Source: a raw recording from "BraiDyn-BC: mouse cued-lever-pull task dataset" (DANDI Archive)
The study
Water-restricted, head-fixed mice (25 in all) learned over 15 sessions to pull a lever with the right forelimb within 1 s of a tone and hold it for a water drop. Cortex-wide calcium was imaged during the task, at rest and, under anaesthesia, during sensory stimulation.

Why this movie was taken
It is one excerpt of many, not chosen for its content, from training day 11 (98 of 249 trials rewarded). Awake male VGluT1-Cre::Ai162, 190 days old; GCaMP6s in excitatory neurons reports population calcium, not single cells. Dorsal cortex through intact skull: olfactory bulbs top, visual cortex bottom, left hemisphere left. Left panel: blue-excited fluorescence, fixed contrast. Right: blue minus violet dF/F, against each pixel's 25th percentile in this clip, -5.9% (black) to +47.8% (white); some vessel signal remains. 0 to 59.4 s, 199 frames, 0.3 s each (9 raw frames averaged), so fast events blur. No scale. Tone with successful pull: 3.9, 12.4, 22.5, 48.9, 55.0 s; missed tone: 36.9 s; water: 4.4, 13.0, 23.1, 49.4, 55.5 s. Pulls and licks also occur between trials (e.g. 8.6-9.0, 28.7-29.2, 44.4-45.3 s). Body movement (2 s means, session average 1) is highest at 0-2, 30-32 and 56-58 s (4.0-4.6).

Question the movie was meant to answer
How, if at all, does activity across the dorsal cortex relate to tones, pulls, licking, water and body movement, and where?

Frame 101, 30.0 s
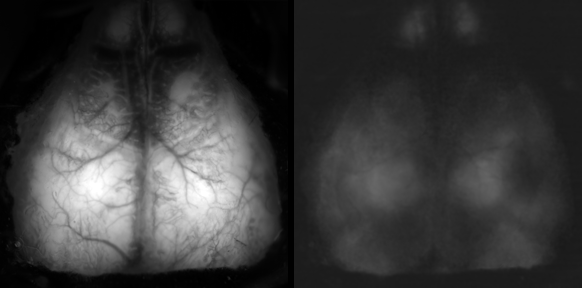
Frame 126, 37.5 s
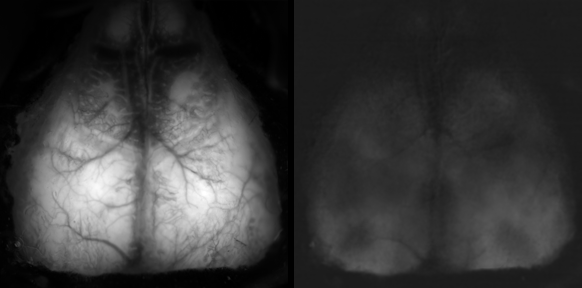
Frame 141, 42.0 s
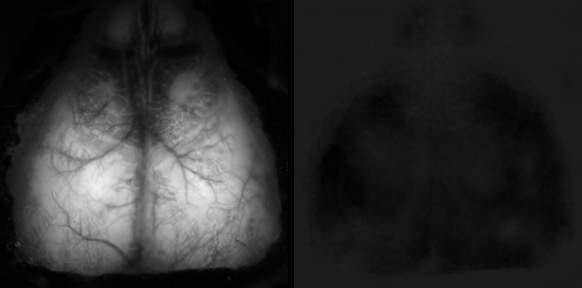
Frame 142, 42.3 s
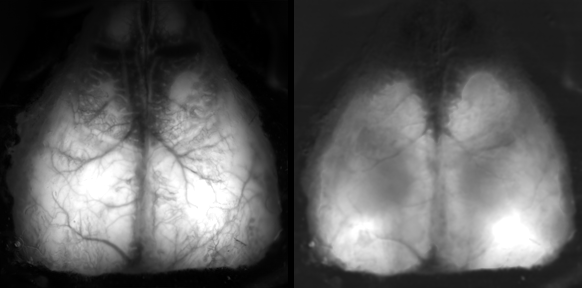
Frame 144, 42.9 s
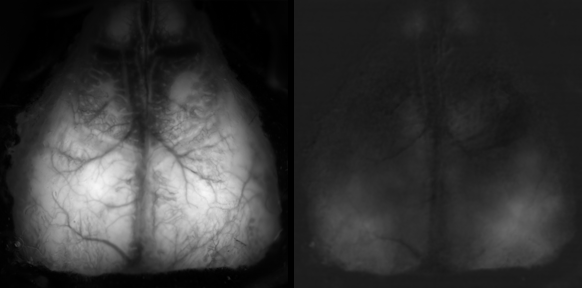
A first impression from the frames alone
Paired notch of low activity in visual cortex, at the site that is hottest in other volleys, seen in the volley at the missed tone. Seen: at 37.2 and 37.5 s each visual cortex has a distinct, nearly mirror-symmetric dim island inside an otherwise active posterior region. By eye it sits at about the same place that goes off scale on the right at 18.6, 21.9 and 42.3 s, and at the left hotspot of 42.3 s. The notes call this volley closely similar to the uncued ones and do not mention the notch. The site reaches far higher dF/F in other volleys, so detector saturation is an unlikely cause. Known: sound can drive inhibition in mouse primary visual cortex. Inference: the tone may have locally suppressed visual cortex within an ongoing volley. Otherwise primary visual cortex may have fatigued or been inhibited while surrounding visual areas stayed active. Against the tone: visual cortex also dips at 11.1 s without one, and a smaller left notch appears near the same place in untoned volleys (39.0 s).

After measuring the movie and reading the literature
Paired quiet spots in one visual-cortex volley
In one burst of activity across the mouse's cortex, as it missed a tone, a small matching patch of visual cortex on each side stayed relatively quiet; similar but shallower patches appeared without a tone in two other mice, so the tone is not needed, but one event cannot show whether it played a part.

What cannot be settled comes first. The tone claim needs full-rate traces for every tone-overlapping volley of the session; only 0.3 s averages of one-minute excerpts were available, with five such volleys in all awake movies. It also needs an atlas or retinotopic map.

The observation stands. At 36.9 s, in 1 of 16 volleys of the clip, a spot in each visual cortex rose less than its surroundings (17.5 v 24.3% left, 25.9 v 30.5% right) for three frames. It is present in blue fluorescence alone, unsaturated, and survives subtraction of the pre-volley frame, so neither the violet correction nor the percentile baseline made it. Nine-frame averaging could hide a brief recruitment lag, although the spot does not fill in. The left spot includes a local feature that recurs in other volleys; the right does not. A flash to the left eye lights the right site in this mouse under anaesthesia, so it is probably V1.

A tone is not necessary. Two other mice show paired islands without one, in 3 untoned volleys. An automatic criterion flags 6 of 57 untoned awake volleys and 1 of 5 tone-overlapping ones (p 0.46); three of the six lie at sites I do not accept. Nor is it sufficient: a missed tone at 12.2 s in another mouse fell on a volley with no notch.

Several measurements go against coincidence. In this same mouse awake, untoned volleys give 0 of 25 and toned 1 of 2. Subtracting the pre-volley frame gives 2 of 5 toned against 4 of 57 untoned (p 0.069), or 3 of 6 against 3 of 56 (p 0.009) if a borderline volley is counted as toned. Of those extra toned hits, one began before its tone and one shows no island on inspection. That subtraction also drops two of my three untoned examples. The untoned islands are shallower in closed depth (2.0, 1.6, 1.0 v 3.5 points).

I therefore say: paired islands are seen; a tone is not required; whether it contributed here is untested. Coincidence with varying V1 participation is about 65%, a tone effect about 25%. Simple fatigue is unsupported, with little power.

The source paper's text and captions do not mention it. The nearest paper opened, PMC6510533, shows bilateral ongoing activity with area differences. The sharply bounded paired omission is what remains possibly new, after limited searches.

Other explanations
Tone-linked suppression within the volley, about 25%. For: timing, dark box, V1 suppression by sound in darkness in print, same-mouse counts and increment counts above. Against: untoned islands in two other mice; no notch in the 12.2 s tone-volley; no local dip at the other five tones here, which lacked a simultaneous large volley. 0.3 s frames cannot order tone and volley.
V1 fatigue alone, about 5%. For: shortest interval (1.5 s). Against: intervals of 1.8 s precede hot volleys (0.98/1.14, 1.05/1.07); interval v ratio rho 0.35, p 0.30 and 0.27, p 0.43 in 11 intervals, little power.
Artefact (vessel, haemodynamics, baseline, saturation, averaging), about 5%. Against: blue-only, unsaturated, survives baseline change, right side hot in other volleys. A fixed feature probably adds on the left.
Propagation lag: 9-frame averaging can turn a late-recruited patch into a dim island. Seen under anaesthesia (frames 83-86). Here the patch does not fill over three frames, which argues against lag, but slow GCaMP decay and averaging prevent exclusion; included in the 65%.
Epileptiform nature of the volleys was not tested.

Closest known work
Nearest: PMC6510533 (opened, passages): ongoing widefield activity is largely bilateral, less so in monocular V1. Same: bilateral spontaneous patterns with differences between areas. Differs: correlations, no island left out of a volley.
PMC6544434 (opened, passages): sounds suppress V1 in darkness. Same: mouse, GCaMP6s, dark. Differs: two-photon averages, no volleys.
PMC5401891 (opened, passages): slow waves form motifs and recruit variable areas. Differs: voltage imaging, anaesthesia to awakening.
PMC5604087 (opened, passages): epileptiform widefield events in GCaMP6 mice, often weak in visual cortex. Differs: other lines; here visual cortex is strong.
PMC5550430 (opened, passages): drug-induced V1 events, no fluorescence decrease in the surround.
PMC9905016 (abstract only): sound-evoked V1 activity predicted by body movements.
Left as new: the sharply bounded, paired central omission within a volley.

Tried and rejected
Dip at all six tones in the clip: only 36.9 s. Interval, previous notch and ring amplitude as predictors: none significant in 12 volleys. Template correlation: amplitude-blind, 0.5-0.6 in many frames, not used. Same-mouse rest, 34.8 s: fixed-site ratios 0.75/0.69, but broad hypoactivity in decay with at most a shallow island, and 0 of 11 volleys pass. rec_16131144: 3 dF/F hits at inconsistent or near-zero-floor sites, not accepted. Pre-volley subtraction moved or removed hits: rec_16130954 frame 192 and rec_16131044 frame 32 drop out, frame 110 stays through frame 111, and frames 167, 159, 116 and 56 appear. White noise under anaesthesia: dark visual cortex at the first, bright at the second. Registration failed once, redone.

